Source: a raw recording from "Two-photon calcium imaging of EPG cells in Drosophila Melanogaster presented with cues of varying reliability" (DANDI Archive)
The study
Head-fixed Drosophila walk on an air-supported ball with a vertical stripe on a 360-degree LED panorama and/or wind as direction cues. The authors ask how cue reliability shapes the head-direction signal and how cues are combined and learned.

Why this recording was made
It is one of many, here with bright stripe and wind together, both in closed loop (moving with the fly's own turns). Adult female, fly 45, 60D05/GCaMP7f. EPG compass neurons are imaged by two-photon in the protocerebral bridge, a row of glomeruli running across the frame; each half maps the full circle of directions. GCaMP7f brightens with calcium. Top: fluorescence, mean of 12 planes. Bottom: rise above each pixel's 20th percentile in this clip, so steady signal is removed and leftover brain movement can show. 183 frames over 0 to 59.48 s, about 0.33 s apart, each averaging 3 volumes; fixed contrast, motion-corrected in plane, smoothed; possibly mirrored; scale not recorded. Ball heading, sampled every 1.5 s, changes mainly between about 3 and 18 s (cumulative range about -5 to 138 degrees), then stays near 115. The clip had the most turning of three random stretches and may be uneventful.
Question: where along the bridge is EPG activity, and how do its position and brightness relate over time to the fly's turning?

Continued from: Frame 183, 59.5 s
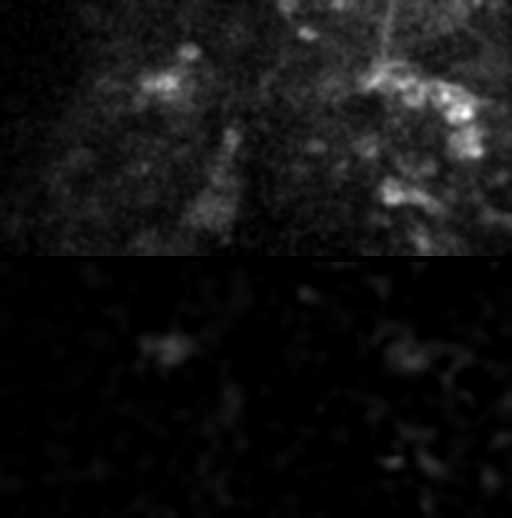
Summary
EPG neurons hold the fly's heading as a bump of activity, copied into both halves of the bridge. In other work, PEN turning input moves the bump, while recurrent excitation, inhibition and sensory cues hold it. At first the bump sat in inner to middle glomeruli of the brighter half and outer to middle glomeruli of the dimmer half, wavering slightly. From about 3.6 s both copies moved the same way along the row, and by 4.6 s the brighter half's bump wrapped to its outer end. It backed up by 6.5 s, wrapped again near 8 s, retreated around 12 s and crossed a third time by 13.1 s. These moves follow the ball, which read 85, 41, 105, 43 and 138 degrees at 4.5, 7.5, 10.5, 12.0 and 13.5 s. The bump advanced further to 15.7 s, stepped back by 17.3 s and forward again by 18.6 s, with little matching in the ball. From about 21 s it settled near the second and third glomeruli from the outer end. GCaMP7f fell until about 23.5 s; afterwards the bump held its place with a small wobble of about 5 degrees, largely shared by both halves.

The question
The movie answers much of it. EPG activity occupies paired patches that move together almost perfectly and wrap at the map's ends (0.0, 8.2 and 14.7 s). Bump position follows the ball's turns, including both large turns back (6.5 and 12.1 s), with a correlation of about 0.95 across the samples of the first 21 s, and it stays put while heading holds near 115 degrees (31.0 and 59.5 s). Brightness relates only loosely: the bridge was about a fifth to a quarter brighter before and during turning than after settling, but it was already bright while the ball was nearly still at 0 to 3 s, and within the turning period its brightness did not follow how fast the bump moved. The baseline subtraction exaggerates the late dimness: the unsubtracted frames still show a clear patch in each half. Heading samples every 1.5 s cannot give the lag or the speed of single turns. Without cue-off trials, the shares of stripe and wind remain unknown.

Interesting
1. From start to settling the bump moved roughly 220 to 240 degrees, about five of eight glomeruli, while the ball turned 115. The mismatch built up in stages: the bump retreated less than the ball between 4.5 and 7.5 s, and crept forward near 15 s with the ball still. The same fly's wind-only recording also gave a bump movement about 1.6 times the ball's; two other flies gave about 0.95 and 1.45. The compass may have run at a gain above one or changed its offset to the cues. Confidence is moderate to low, because glomerular boundaries are unclear. Full-rate ball and cue records with segmented glomeruli would test it.

2. While the ball stood at 115 degrees, the faint bump still wobbled by about 5 degrees, and the two halves wavered together (correlation about 0.6, unchanged after allowing for measured sideways tissue shifts). This may be noise in the ring network itself. Confidence is moderate, since depth movement cannot be excluded. Imaging with a calcium-independent marker, with cues on and off, would show whether it is neural and whether cues restrain it.

3. Two putative EPG cell bodies changed differently: the one near the midline was bright at 0.0 and 8.2 s but faint by 31.0 s, while the one beside the dimmer half rose from about 4.9 s, peaked near 13 s as the bump lay at the map's edge, and fell once it moved on. Each soma may carry its own heading tuning. Confidence is moderate to low because depth can shift. Single-cell labelling, plotted against bump position, would test it.

